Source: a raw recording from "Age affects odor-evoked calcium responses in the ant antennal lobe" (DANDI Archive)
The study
The authors use volumetric two-photon calcium imaging of the antennal lobe in living clonal raider ants (Ooceraea biroi) to ask whether odour coding differs between young, nurse-like workers (about two weeks old) and older, forager-like workers (about two months old). Ants received five general odorants, two alarm pheromones or paraffin oil solvent; odours were at 3% or 48%.

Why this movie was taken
It is one recording of many, from a 60-day-old worker given 48% ethylpyrazine, a general odorant, triggered from 2.4 to 7.4 s. GCaMP6s in Orco-positive olfactory sensory neurons reports calcium in their axons in the glomeruli. Right antennal lobe; up is lateral, right is anterior. Top row: mean of 4 planes 25-70 µm deep; bottom row: mean of 4 planes 85-130 µm deep. Left: fluorescence, contrast set per row. Right: dF/F against the first 3 volumes (dark grey none, brighter a rise, black a fall). 40 volumes, 1.21 s apart, 0 to 47.18 s; 0.385 µm per pixel. Only 8 of 33 planes are used, so glomeruli elsewhere are missed. Planes are aligned in x and y only: depth shifts can cause flicker or mottling, and bleaching slow dimming. It may be uneventful.

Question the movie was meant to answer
Does calcium in the antennal lobe change around the odour delivery in this older ant, and if so where, when and for how long?

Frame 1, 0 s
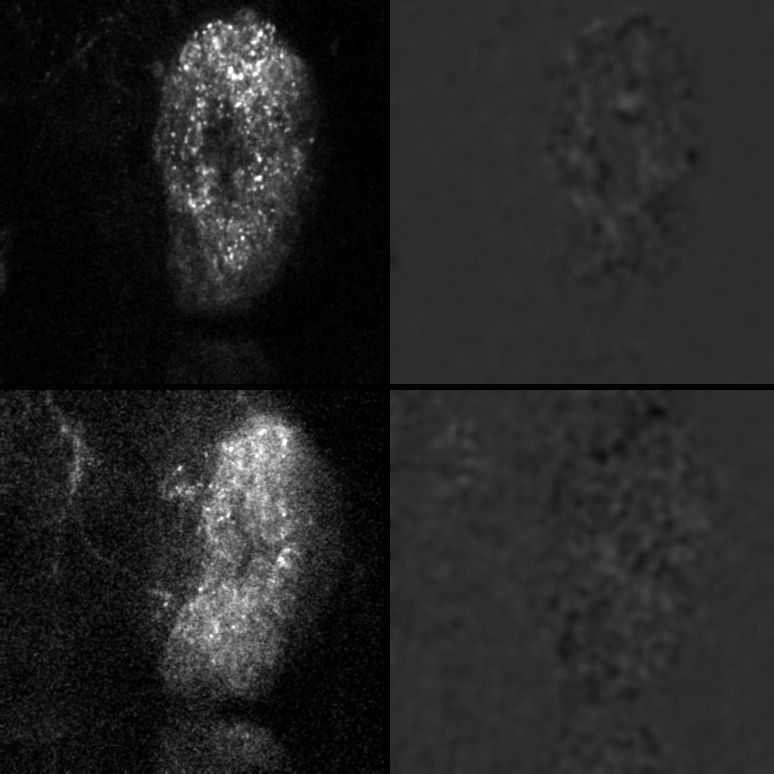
The antennal lobe is the ant's first olfactory relay, and the labelled tissue here is the input side: axon terminals of Orco-positive sensory neurons whose cell bodies sit in the antenna. From other work, each neuron typically uses one odorant receptor with Orco, and axons sharing a receptor converge on a glomerulus, of which this species has about 500. Odorant opens the receptor channel, spikes travel down the antennal nerve, and calcium entering the terminals triggers transmitter release onto projection and local neurons. GCaMP6s therefore reports presynaptic input, with slow decay, rather than lobe output. Ethylpyrazine will test which glomeruli receive that input in a forager-age worker.

The lobe is at rest, before odour. Sensory terminals fill an oval neuropil with punctate fluorescence, densest laterally in the shallower planes, around a dimmer core probably occupied by unlabelled neurites of central neurons. Deeper terminals form lateral and medial masses, and thin labelled fibres lie posterior to them. Resting fluorescence mixes sensor abundance with basal calcium, so brighter terminals need not be more active. The dF/F shows only fine mottling and no glomerulus-sized rise, but this volume belongs to its own baseline, so near-zero change is expected and steady spontaneous firing would be hidden.

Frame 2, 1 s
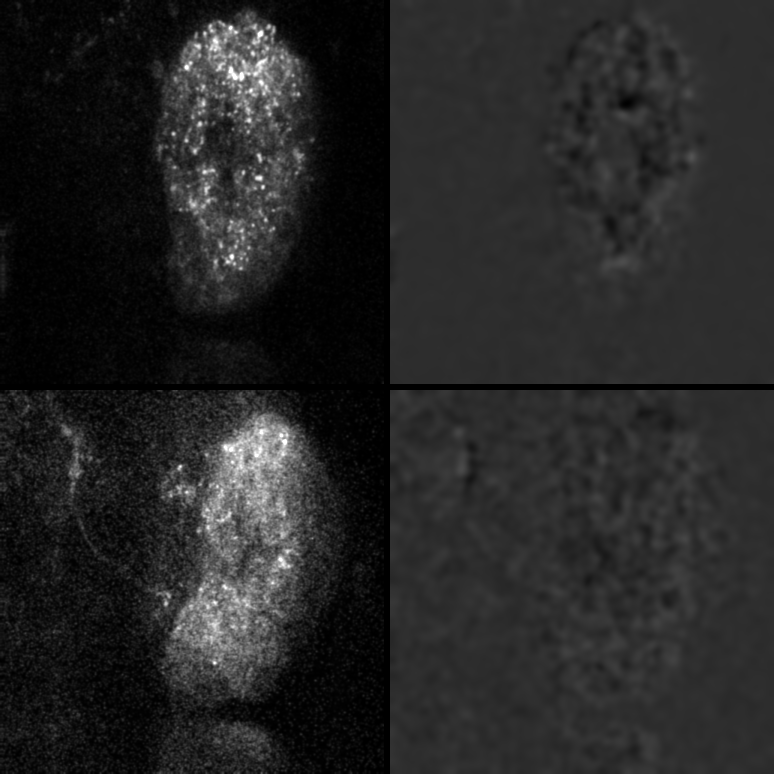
The sensory terminals are still at rest about a second before the odour trigger, and no glomerulus gains or loses calcium convincingly. In the shallower planes the dF/F is patchier, with small falls scattered through the punctate neuropil. The strongest lies beside a small rise in the lateral half, and a faint bright rim borders the medial end of the darker patches. Such side-by-side gains and losses fit bright terminals moving slightly in or out of the sampled planes better than inhibition of receptor neurons, which should dim whole glomeruli.

The deeper planes support this: the thin fibre posterior to the lobe now shows a longer curved stretch, and its dF/F is a paired light and dark edge. The living brain has probably shifted slightly, perhaps through muscle or haemolymph movement. This sets the flicker level: an ethylpyrazine response should fill a coherent glomerulus-sized patch and persist over several volumes.

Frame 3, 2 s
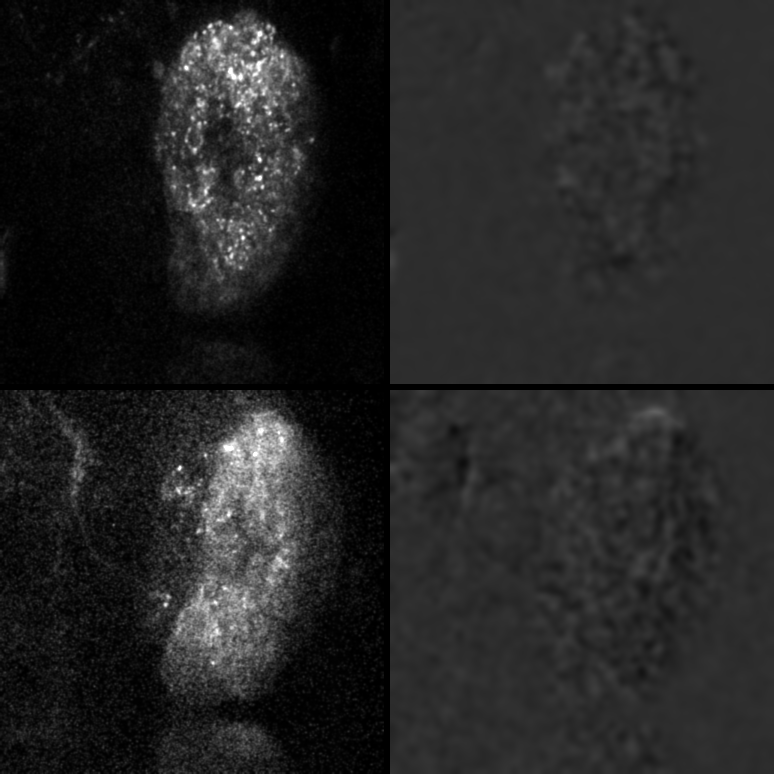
The sensory terminals have not visibly responded as the odour trigger begins. Ethylpyrazine probably has yet to reach the antenna, and any first spikes would still need to raise terminal calcium enough for GCaMP6s to report. In the shallower planes, the strong local fall seen a second earlier has gone and the dF/F is nearly flat, which supports tissue movement over inhibition of a receptor class.

The deeper neuropil is more mottled, with a thin bright crescent along its lateral edge and dimming along its anterior flank. The fibre posterior to the lobe has reversed its paired edges, now dark posteriorly and light anteriorly. An edge-hugging crescent and a reversed fibre signal fit the brain shifting or deforming slightly between volumes better than calcium entering a glomerulus, though a single volume cannot exclude a small lateral rise. This is the last baseline volume, so the comparison still includes itself.

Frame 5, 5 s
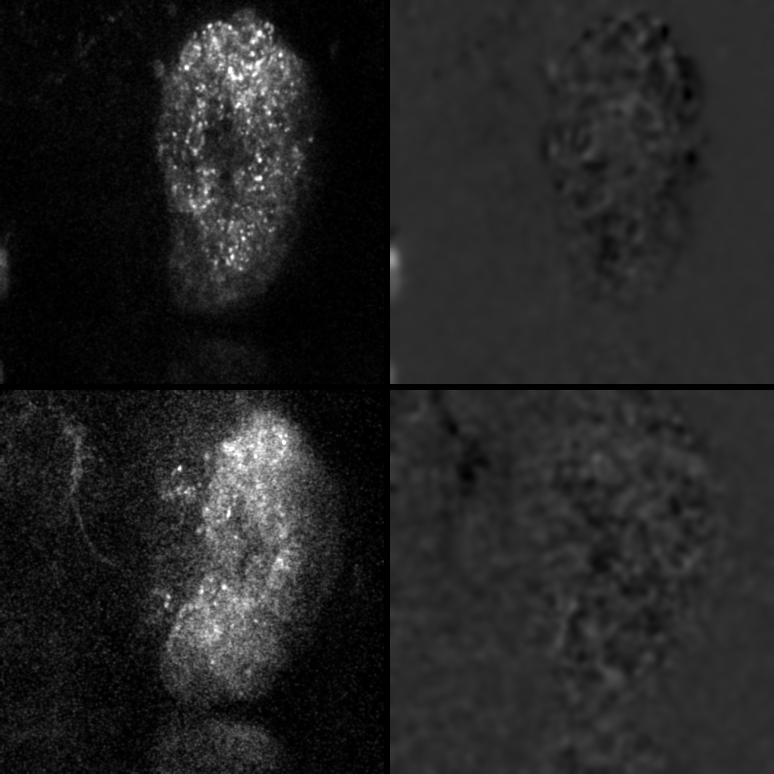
The receptor neurons show no convincing calcium response about 2.4 s into the odour command. Ethylpyrazine may still be travelling to the antenna, or the few responding glomeruli may lie outside the sampled planes or below the flicker. In the shallower neuropil, small dark patches deepen along the anterior flank and medial end, but they sit among fine light ones, and the punctate terminals keep their pattern. That fits a growing depth shift better than odour-driven inhibition.

The lateral crescent in the deeper planes has gone by about 4 s, which weakens the idea that it was an early calcium rise. Faint lighter spots now appear near the lateral and medial ends, too small and too brief to call glomerular activation.

The largest rise lies outside the lobe: at the posterior edge of the field, a structure brightens progressively and occupies more of the view, probably tissue moving in. The posterior fibre meanwhile dims in dF/F and shows more of its curve, again suggesting movement.

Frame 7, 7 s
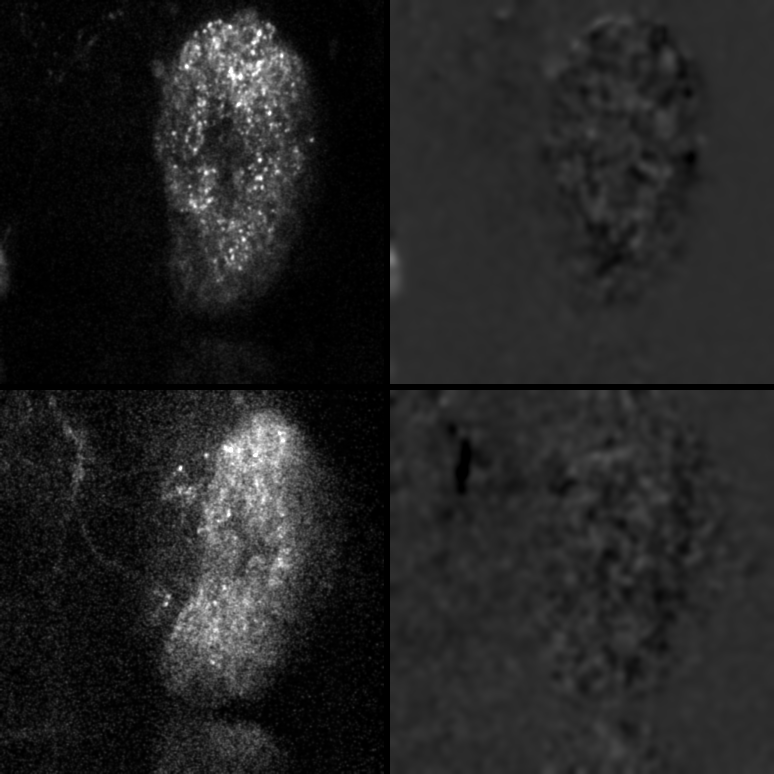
The receptor neurons still send no clear ethylpyrazine signal into the sampled glomeruli, although the odour command is almost over. By now, terminals receiving strong sustained input should have built up enough calcium for GCaMP6s to show it as a filled patch. Instead, fine gains and losses rearrange between volumes while the punctate terminals keep their pattern. The best candidates are two faint, smoother light patches in the shallower anterior-lateral neuropil at 7 s. They are roughly glomerulus-sized but weak and absent a second earlier, so they count only if they persist.

The deeper lateral and medial masses also show no lasting rise, and a short light band laterally at 7 s is equally new. The posterior fibre's dF/F loss deepens and narrows into a dark streak, while its curved stretch lies in a slightly different place. This suggests the fibre has left its baseline position rather than lost calcium. The structure at the posterior edge remains bright but has stopped growing.

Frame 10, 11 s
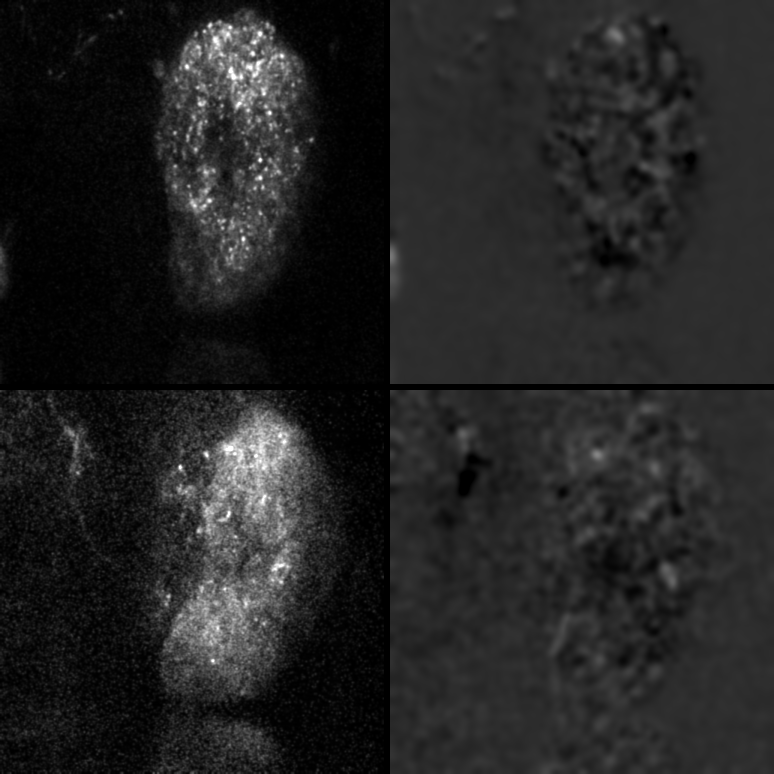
A small group of sensory terminals at the shallow lateral tip of the lobe now gains fluorescence, the first rise here that builds from volume to volume instead of flickering. It is faint at 8 s, about 1 s after the command ended, and reaches roughly a third above baseline by 11 s. The bright puncta around it keep their places and brightness, so local calcium entry is a reasonable reading, and the onset is early enough for a slow or late ethylpyrazine response. It covers only about 5 µm, so it may be part of one glomerulus. A second small spot, in the deep anterior-lateral neuropil, appears at 10 s and strengthens at 11 s. The shallow anterior-lateral candidates from 7 s do not grow.

Movement continues alongside. The posterior fibre's dF/F loss shrinks at 10 s and returns at 11 s beside a small gain, and at 11 s a thin light line traces the posterior border of the deep medial mass. Further small rises appear at 11 s in the deep lateral and anterior neuropil. These arrive in one volume with the shift, so displacement explains them more easily than the tip rise, which began earlier, but a bright structure entering the sampled depth could mimic either.

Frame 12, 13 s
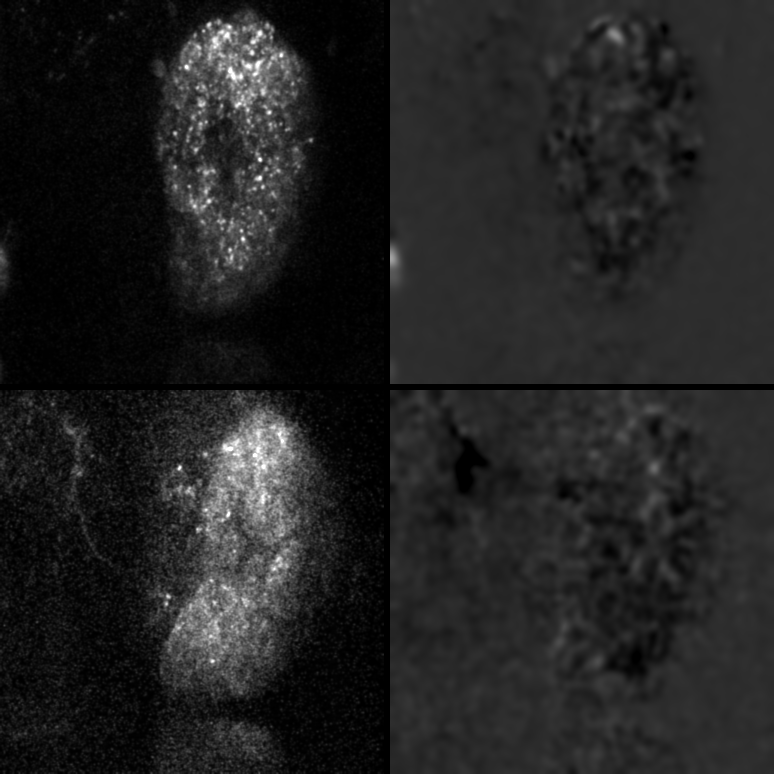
The two small groups of sensory terminals that began to brighten just after the odour command are still elevated 5 to 6 s after its end, so they are now the best candidates for ethylpyrazine-driven calcium. The shallow lateral tip holds at about 40% above baseline through 12 and 13 s. The deep anterior-lateral spot stays at 25 to 30%, with no return toward baseline. Both are compact, 4 to 5 µm across, and so may be only part of a glomerulus or a few axon endings. The tip has dark flanks, which would also fit displaced terminals, but the puncta around it have not moved. The faint shallow anterior-lateral candidate stays weak.

The other rises that came with the 11 s shift behave differently. The deep anterior one is gone by 12 s and the deep lateral one fades by 13 s, as does the line along the medial mass, so movement explains them better than calcium entry. The posterior fibre now shows a long, thin curve while its dF/F loss enlarges, consistent with a different stretch lying in the sampled depth. New dark patches at the anterior side of the deep medial mass are equally recent, so they are probably displacement rather than inhibition.

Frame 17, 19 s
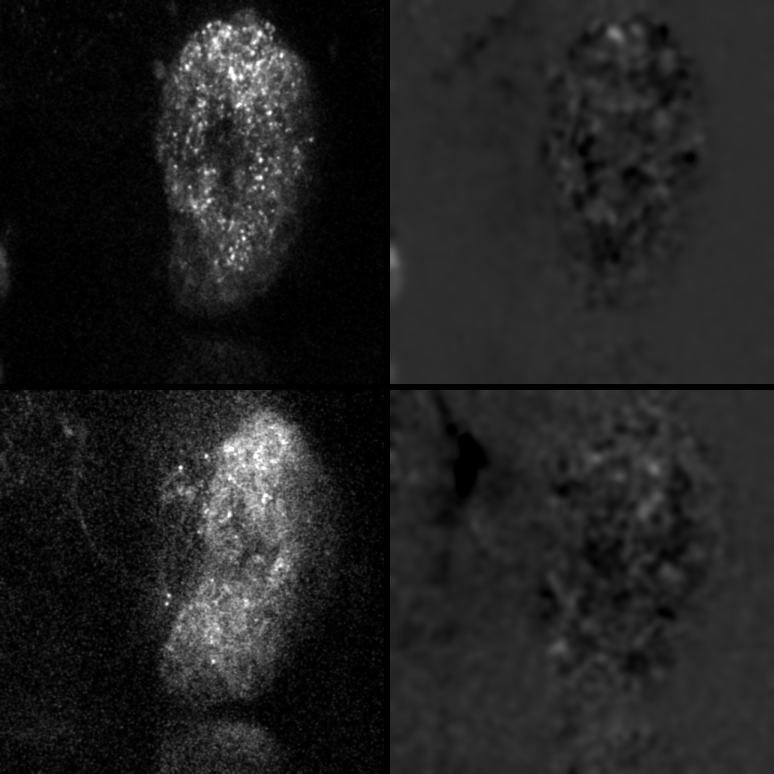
Two small groups of sensory terminals keep a raised fluorescence 7 to 12 s after the command ended, while most of the lobe only flickers. The shallow lateral tip reaches its highest level, about 44% above baseline at 16 to 17 s, and is a little lower by 19 s. The deep anterior-lateral spot varies between about 20 and 35%. A smooth climb over several seconds followed by a plateau fits slow calcium build-up and clearance. In fly sensory terminals, intense odour can keep presynaptic calcium high after the electrical response has ended (PMC4994068), so persistence alone does not rule out lingering ethylpyrazine input. Neither site fills a glomerulus, and a lasting change of depth could also hold them bright.

A compact deep anterior rise at 16 s, where one had flashed at 11 s, weakens by 17 s, and dark patches between the lateral and medial masses keep changing shape. These look like depth flicker rather than excitation or inhibition of receptor neurons.

The posterior fibre's dF/F loss stays large and its curve is faint by 19 s, so less of it lies in the sampled depth.

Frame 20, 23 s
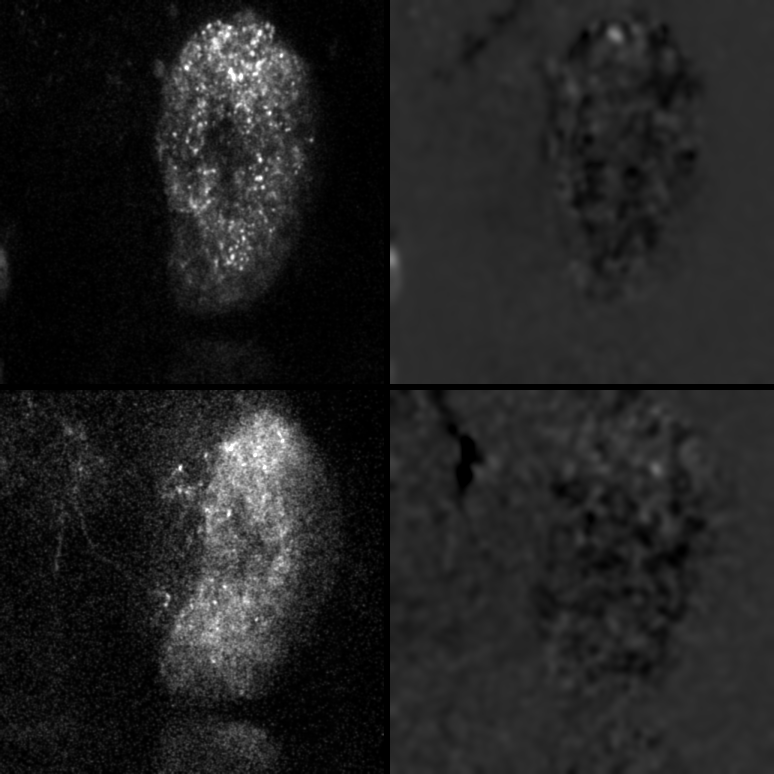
The shallow lateral tip and the deep anterior-lateral spot remain elevated 13 to 16 s after the command ended, at about 37% and 20 to 27%, even as the brain moves again. No further group of sensory terminals joins them. That they stay up while the surrounding neuropil darkens favours slow local calcium over simple movement, although neither spreads into a filled glomerulus.

The fibre posterior to the lobe shows the movement best: its curve returns at 22 s, and by 23 s two diverging strands are visible while its dF/F loss shrinks, so it moves in and out of the sampled depth. A branched neurite or tracheal-like process is possible, but its identity is unknown.

The deep neuropil becomes more broadly dark at 22 and 23 s, especially centrally and anteriorly, just as the fibre changes. Its average fluorescence falls to about 7% below baseline at 22 s and is slightly higher a volume later. Bleaching cannot reverse, so the patchiness and timing favour displacement over inhibition of receptor neurons, perhaps on top of some slow bleaching.

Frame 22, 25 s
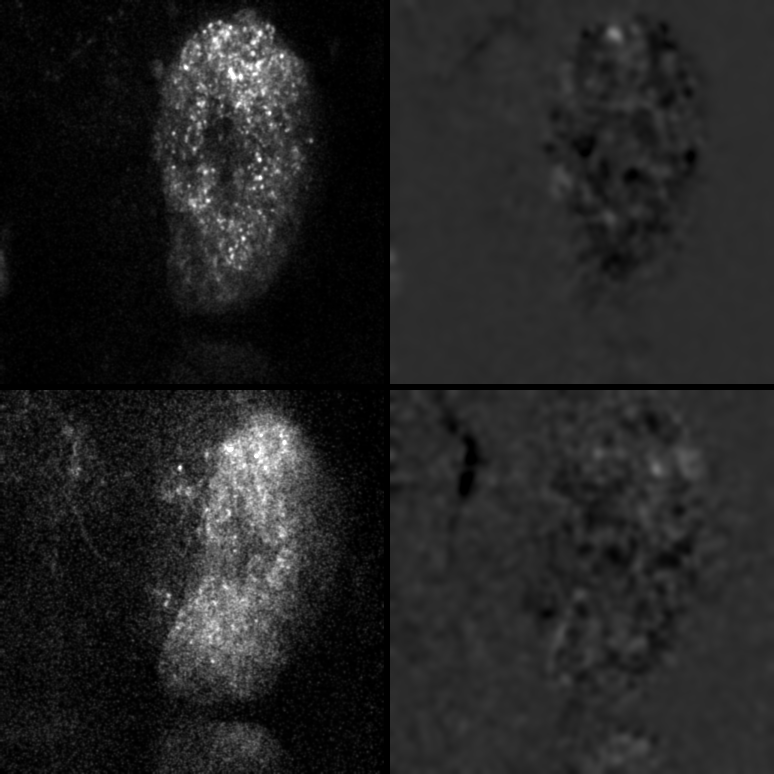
The small groups of sensory terminals that brightened after the odour, at the shallow lateral tip and in the deep anterior-lateral neuropil, remain raised 17 to 18 s after the command ended, while the brain shifts again. Beside the deep spot, at the anterior-lateral edge, a smoother and larger patch about 10 µm across strengthens from 23 to 25 s, reaching some 15%. Its size and filled shape are closer to a whole glomerulus than the spot, but such a late start argues against direct ethylpyrazine input, leaving spontaneous activity or displacement.

Displacement is a strong alternative for this patch because unrelated tissue changes with it. By 25 s the light line along the posterior border of the deep medial mass, first seen at 11 s, has returned, and separate labelled tissue medial to the lobe brightens. The structure at the posterior edge of the field loses most of its rise, and one of the two fibre strands fades. The broad deep darkening also eases at 24 s, which fits a reversible shift better than bleaching or inhibition.

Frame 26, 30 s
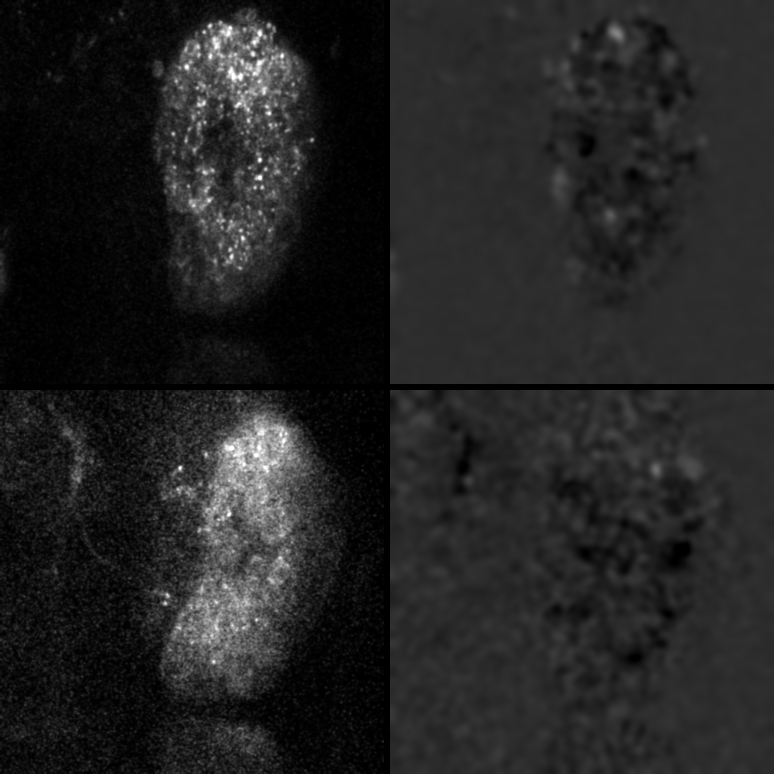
The shallow lateral tip and deep anterior-lateral spot stay bright 19 to 23 s after the command ended, although the brain swings part of the way back toward its baseline position. The posterior fibre's dF/F loss shrinks at 27 s, nearly vanishes at 28 and 29 s as a long stretch of its curve is visible, then returns at 30 s, and the lobe's average fluorescence recovers and dips with it. A rise caused only by that movement should have fallen at 28 s. Instead the tip remains near 38% and the spot is at its brightest, about 40%. That favours lasting calcium in a few terminals, but the fine pattern of puncta does not fully return, so a smaller persistent offset remains possible.

The smoother deep anterior-lateral patch also holds at roughly 14 to 17% through 30 s. Since it does not follow the fibre, weak activity in one glomerulus is possible, though its late start still separates it from the odour.

By 30 s the medial mass's border line and the rise in tissue medial to the lobe have gone, and anterior dark patches deepen, probably through another shift rather than inhibition.

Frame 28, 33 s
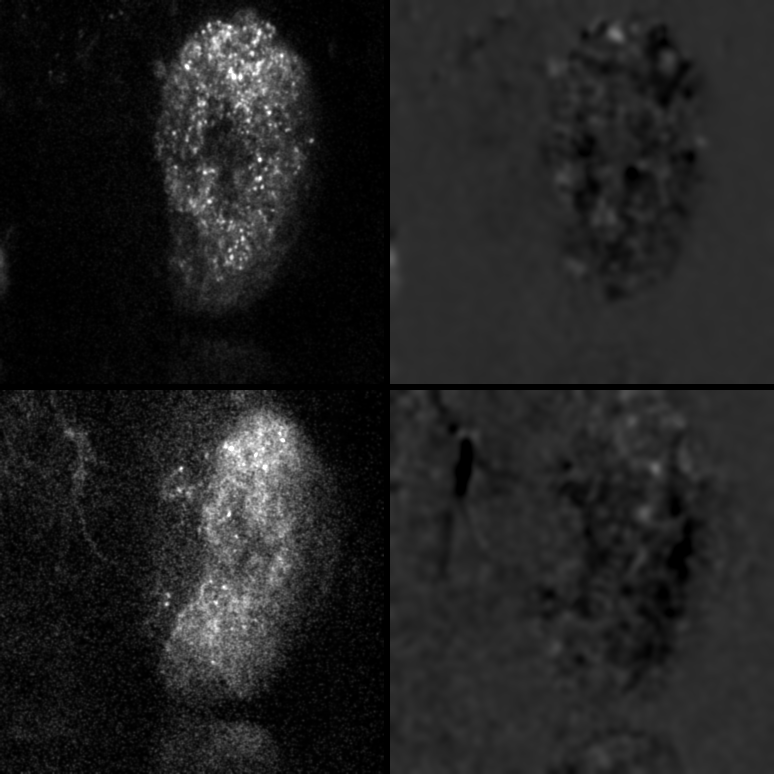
The brain shifts away from its baseline position again, while the shallow lateral tip and the deep anterior-lateral spot keep a raised signal 24 to 25 s after the command ended, at about 35% and 27%. At 31 s part of the posterior fibre's curve still runs toward the labelled puncta beside the deep medial mass. By 33 s less of it is visible, while its dF/F loss is stronger, with a dark streak and a thin light one trailing from it, as expected when a process lies along a new path. The structure at the posterior edge of the field also brightens again.

The deep neuropil loses signal in a long band along its anterior flank by 33 s, where the lobe's dim margin recedes. Inhibited receptor neurons should dim whole glomeruli, so a continuous edge band fits tilt or displacement better.

The smooth deep anterior-lateral patch changes with this shift, becoming ring-like and almost level with baseline at 31 s and a narrow crescent at 33 s. This weakens it as filled glomerular activity, whereas the compact spot beside it barely changes. Another small spot medial to it has yet to prove lasting.

